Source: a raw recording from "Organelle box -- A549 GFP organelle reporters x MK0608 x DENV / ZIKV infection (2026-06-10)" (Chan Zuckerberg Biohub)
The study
Live A549 human lung adenocarcinoma cells carry one GFP organelle marker and one mCherry virus reporter. Wells are uninfected or given the virus matching the reporter, with MK-0608 (inhibitor of viral genome replication) or DMSO vehicle, and imaged in 3D on a spinning-disk confocal.

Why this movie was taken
It is one of 16 fields of the Zika plus 30 uM MK-0608 condition (well D4), to set beside Zika plus DMSO and uninfected wells. Fields of one well may overlap and are not independent replicates. Top left: GFP-SEC61B (endoplasmic reticulum), maximum projection that may miss part of the cell depth. Top right: label-free phase, one plane. Bottom left: mCherry pAL17, ZIKV translocation sensor; from general knowledge, such sensors are ER-anchored and move into the nucleus when cut by viral protease. Bottom right: merge, GFP green, mCherry magenta. 0.352 µm per pixel. Four frames, 0, 6, 12, 18 h after the first; filming began a few hours after virus addition. Virus dose and time of drug addition are not given. Fixed contrast, gamma 0.7; bright parts can saturate. Bleaching, drift and focus are uncorrected; cells may move, divide or detach between frames.

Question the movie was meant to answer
With Zika virus and MK-0608 present, do the sensor's distribution, the ER marker or the cells change over 18 h, and if so how and when?

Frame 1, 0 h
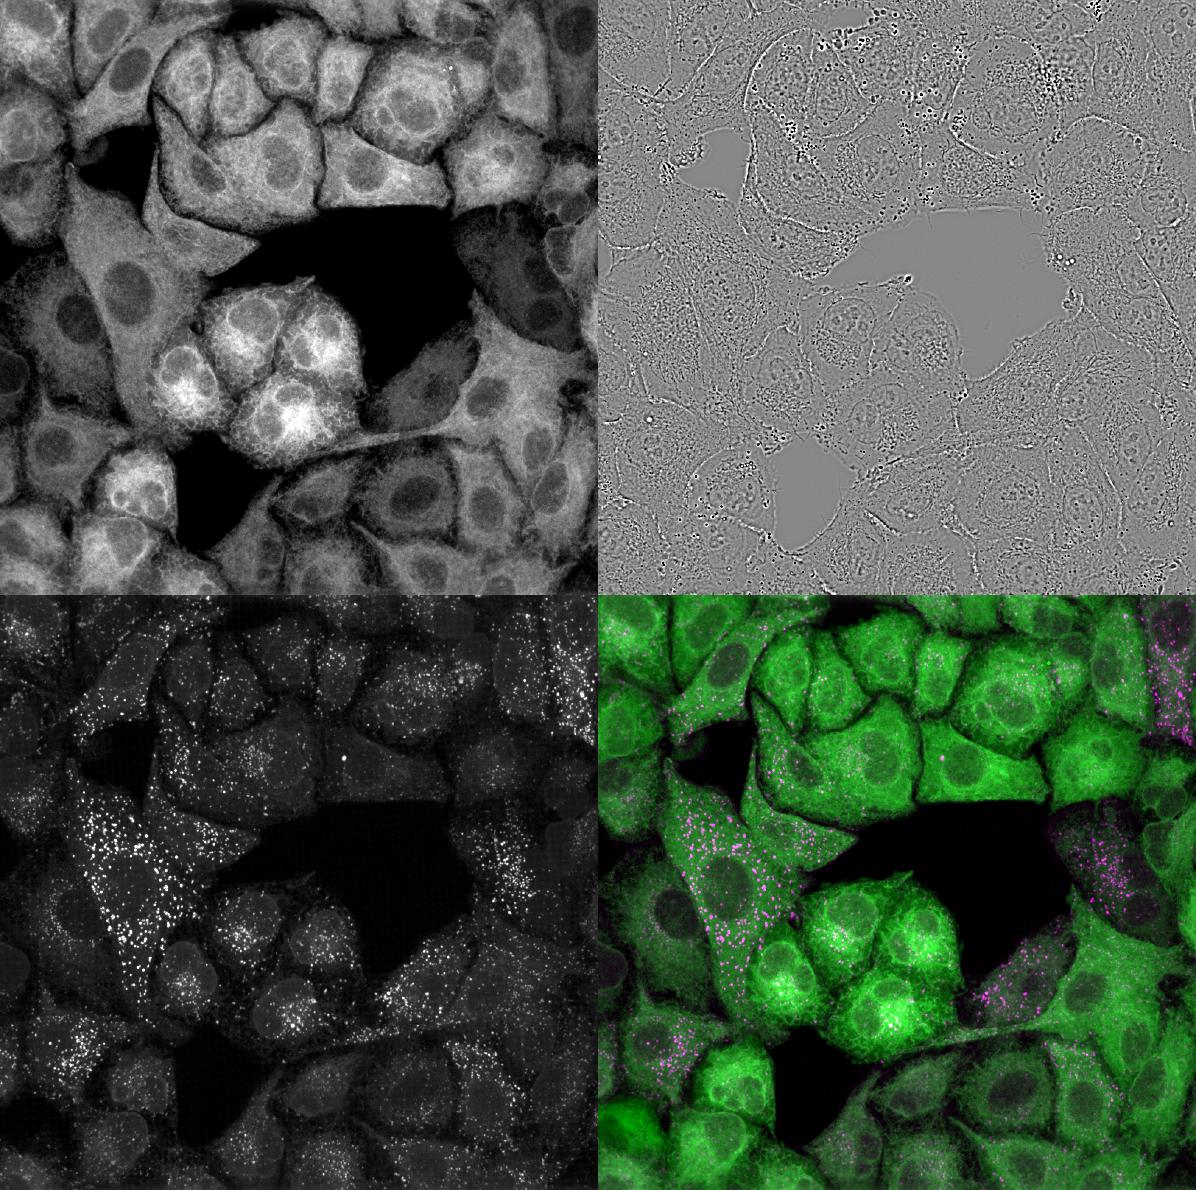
These A549 cells form a nearly confluent epithelial sheet with a few bare gaps, and their endoplasmic reticulum (ER) is where Zika would translate its polyprotein and build replication compartments. GFP-SEC61B, a translocon subunit, traces this membrane as nuclear rims, dense perinuclear ER and peripheral tubules around dark nuclei. The mCherry sensor should stay anchored to the ER until the viral protease NS2B-NS3 cuts it, releasing mCherry to enter nuclei. MK-0608, a nucleoside analogue, should block genome copying; incoming genomes could still be translated, but probably yield too little protease for a strong signal. The experiment asks whether that block holds for 18 h.

At this point there is no clear sign of widespread sensor cleavage: the sensor lies in cytoplasmic puncta over a faint haze, and no nucleus stands out as strongly filled. The puncta are probably sensor held in lysosomes or aggregates, since mCherry resists acid and proteolysis; their number varies greatly between cells and does not track SEC61B level, suggesting uneven expression or turnover. Four compact cells beside the large gap concentrate ER next to indented nuclei, whereas spread neighbours have a more even ER. This could resemble viral remodelling, but cell thickness in a projection and clonal variation explain it equally well, so it serves as a baseline.

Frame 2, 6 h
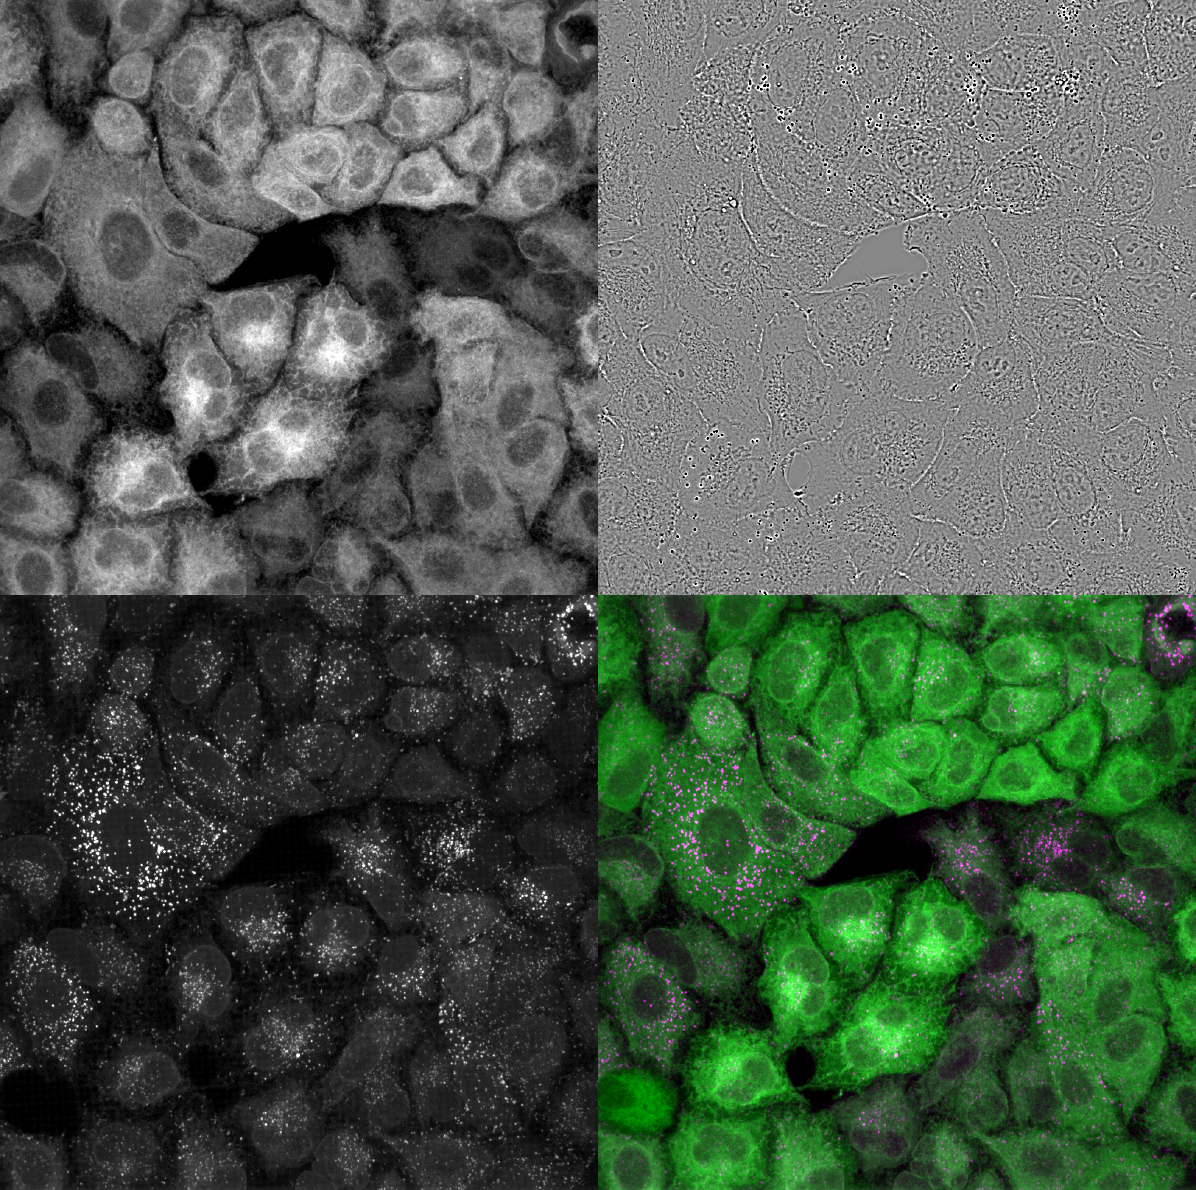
The sheet is healing over its bare areas, and nothing in it points to widespread Zika protease activity. Cells spread and crawl into the free space: dim-SEC61B cells now occupy much of the large gap, and the puncta-rich cell beside it has changed from elongated to broad. The upper cluster holds more, smaller cells, and two small rounded cells lie where one elongated cell was; both suggest divisions, although none was caught at 6 h spacing.

The sensor remains in cytoplasmic puncta with no strongly filled nucleus. Uninfected cells look the same, but Zika wells without drug do not: by this time some of their nuclei already fill and many cells have tight, bright ER foci. The quiet sheet here therefore fits a replication block or delay better than simply too early a time. One SEC61B-positive cell at the field edge shows almost no sensor in either frame, so it could not report cleavage.

The four compact cells have flattened, with clearer peripheral ER tubules, yet keep dense ER beside their nuclei. That persistence makes thickness alone a weaker explanation. Dense ER beside indented nuclei also occurs in some uninfected cells, so it need not mean early infection.

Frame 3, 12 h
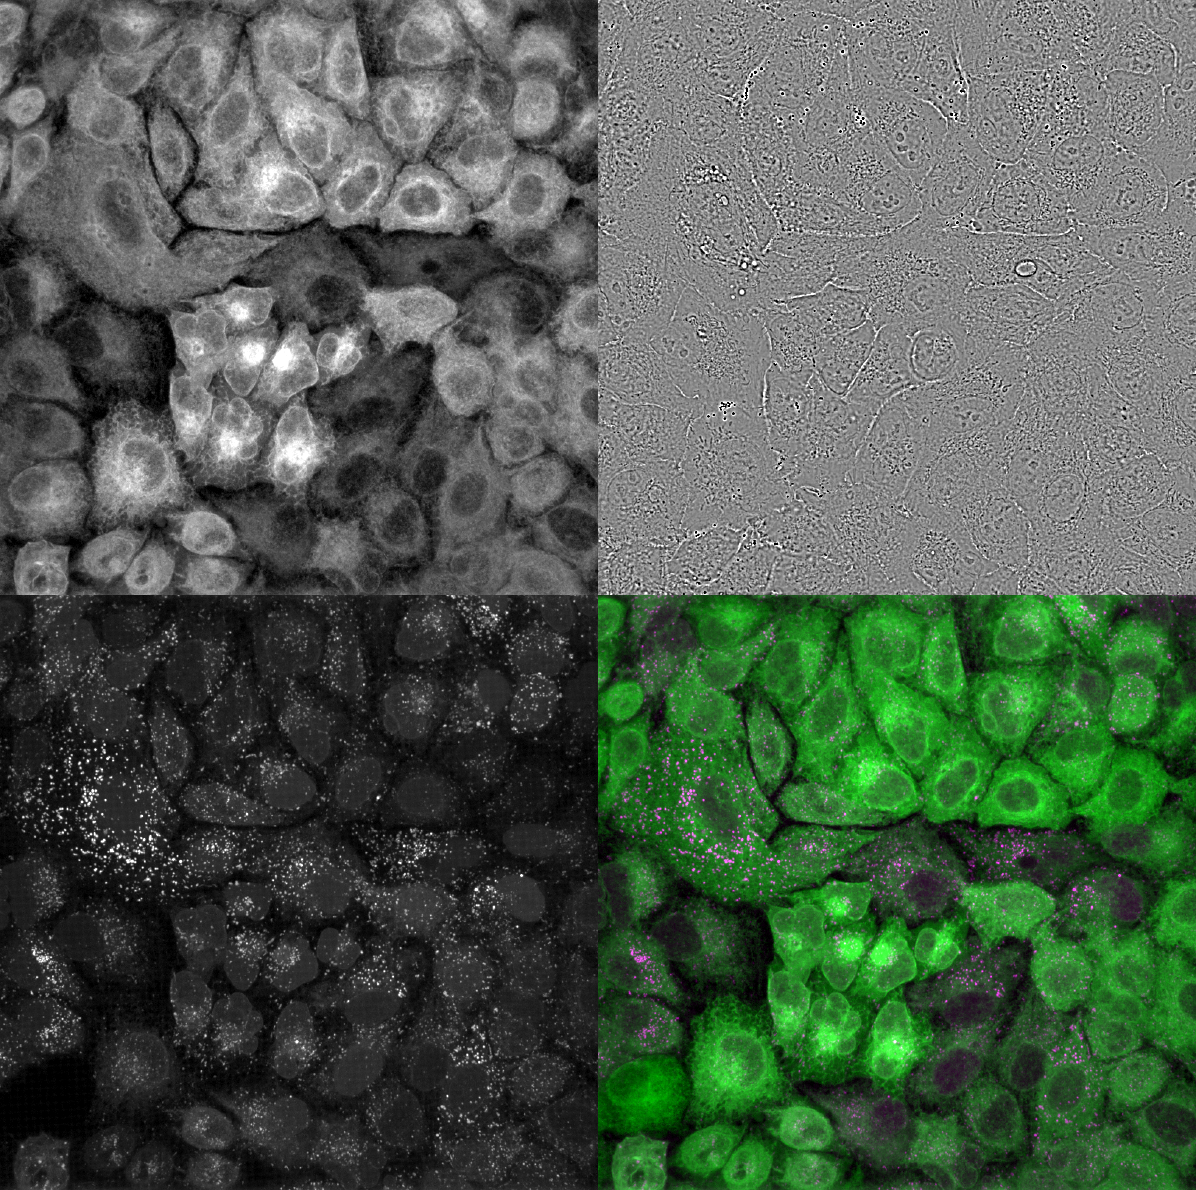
The epithelium is still proliferating and has sealed the large gap, mainly with dim-SEC61B cells, so any infection or drug effect is not stopping growth here. The four compact cells have become about eight smaller ones in the same place. Mitosis was not caught, but one near-synchronous round of division is the best explanation and would suit sisters of a recent clone; a similar bright neighbour stayed single and spread. The daughters gather ER beside often indented nuclei as their mothers did, but several now hold it in a tighter, brighter spot. Inheritance and crowding could contribute, yet such tight foci are scarce in uninfected wells and common in Zika wells without drug, so early viral remodelling is at least as likely.

The sensor still lies mostly in puncta, but several nuclei, clearest in dim-SEC61B cells, now stand out faintly above the cytoplasm, which none clearly did at 6 h. Uninfected nuclei stay level with or below their cytoplasm, with or without MK-0608, so this is probably the first low-level cleavage, by protease translated from incoming or residual replicating genomes. Filling remains far weaker and rarer than in undrugged Zika wells at the same time, so infection is still strongly restrained.

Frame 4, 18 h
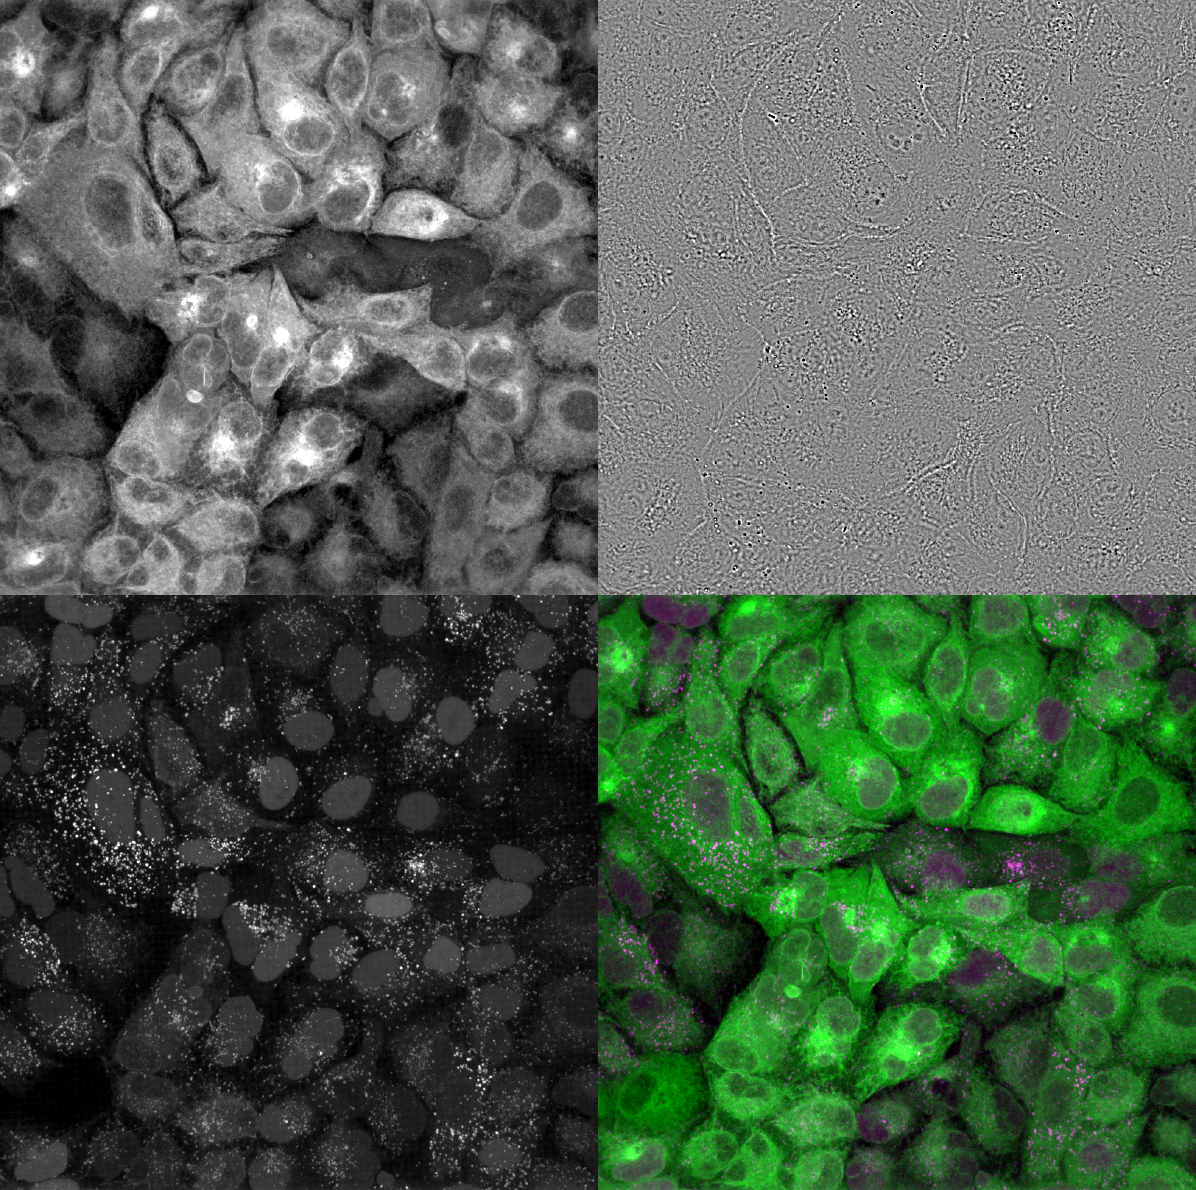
The sensor's mCherry has now moved into nuclei across much of the sheet, the clearest response so far. Smooth nuclei stand out above their cytoplasm in both bright and dim SEC61B cells, with about three times as many clearly filled as at 12 h; puncta persist and some cells remain unfilled. In the large puncta-rich cell nuclear mCherry nearly doubles while its cytoplasmic haze falls, as expected if anchored sensor is released. The sensor-poor edge cell keeps SEC61B but has no nuclear mCherry, arguing against GFP bleed-through. Uninfected wells do not fill over the same 18 h, with or without MK-0608, so viral protease is the best explanation. Undrugged Zika wells reach this stage between 6 and 12 h, so the drug well looks delayed rather than protected. Incomplete block or late dosing could explain the escape; in Vero cells this drug loses potency when added later than about 10 h after infection (PMC4862633).

Tight ER foci beside indented nuclei now appear in several cells outside the compact cluster. They are frequent in undrugged Zika wells and rare in uninfected ones, so viral remodelling is more likely than crowding; Zika is known to gather ER near the nucleus (PMC10754076). The cluster's cells have spread, some apparently with lobed or multiple nuclei, and the sheet shows no widespread rounding or detachment.

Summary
Zika translates its polyprotein at the ER, where NS2B-NS3 protease should cut the anchored sensor and free mCherry to enter nuclei; MK-0608 should limit this by blocking genome copying. At 0 h the sensor lay in cytoplasmic puncta, probably lysosomes or aggregates, over a faint haze. By 6 h cells had spread into the gaps while the sensor pattern held. By 12 h the sheet had sealed the large gap, four compact cells had apparently become about eight, several of them with tighter ER foci, and several nuclei stood out faintly. Between 12 and 18 h mCherry became clearly nuclear across much of the sheet, in cells with bright and dim SEC61B, although puncta persisted, and tight ER foci beside indented nuclei appeared in several cells outside the compact cluster. The sheet stayed attached, without widespread rounding. Uninfected wells showed neither change, with or without drug, while Zika plus DMSO wells showed both earlier and more strongly. The movie therefore probably shows infection that is delayed, not abolished, by MK-0608.

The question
Largely answered with the control wells. The sensor's distribution changes: nuclei are not clearly filled at 0 or 6 h, faintly so in some cells at 12 h, and widely at 18 h. In the uninfected fields checked, no sampled nucleus rose more than 1.5-fold above its cytoplasm, so spontaneous mCherry release is unlikely. Zika plus DMSO fields begin filling by 6 h and pass this field's 18 h level by 12 h, a delay of roughly 6 to 12 h with drug; a second field of the same drug well shows the same timing. SEC61B gathers into tight perinuclear foci, slightly at 12 h and more at 18 h, again later and in fewer cells than with DMSO. The cells spread, probably divided and closed the gaps by 12 h, with no widespread loss, whereas DMSO fields contain blebbing cells by 18 h. Each condition is one well, and dose and drug timing are unknown, so the delay's size and mechanism remain uncertain; viral RNA and NS3 measurements would show whether genomes were still copied.

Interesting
First, cells in the compact cluster look larger at 18 h than at 12 h, and one seems to hold several nuclei, a smooth SEC61B haze and a compact, bright-rimmed SEC61B-rich body, while its nuclei fill less than its neighbours'. Similar bodies and smooth ER are common in undrugged Zika fields and were not seen in uninfected ones, so infection may be involved. Fusion or failed cytokinesis could explain the nuclei, but so could overlap in the projection. Confidence is low; z-stacks, a membrane label and faster imaging would test it.

Second, neighbours differ at 18 h: many nuclei fill, while some cells with spread, even ER keep dark nuclei under a visible cytoplasmic sensor haze. These cells carry sensor they have not cut, so uneven infection or drug response fits better than missing sensor, though other dark cells simply have little sensor. I am fairly sure of the difference, less of its cause; staining for NS3 and viral RNA, with total mCherry per cell, would separate these.

Third, the large puncta-rich cell keeps one main large nucleus and many puncta in all four frames without visibly dividing, while its nuclear mCherry nearly doubles between 12 and 18 h. A similar giant, puncta-rich cell in an uninfected well does not fill its nuclei, so the puncta are not a sign of virus and do not by themselves release mCherry into nuclei. It may be polyploid or senescent with heavy lysosomal storage. Persistence is fairly certain, the state a guess; DNA content, LAMP1 and senescence markers would test it.

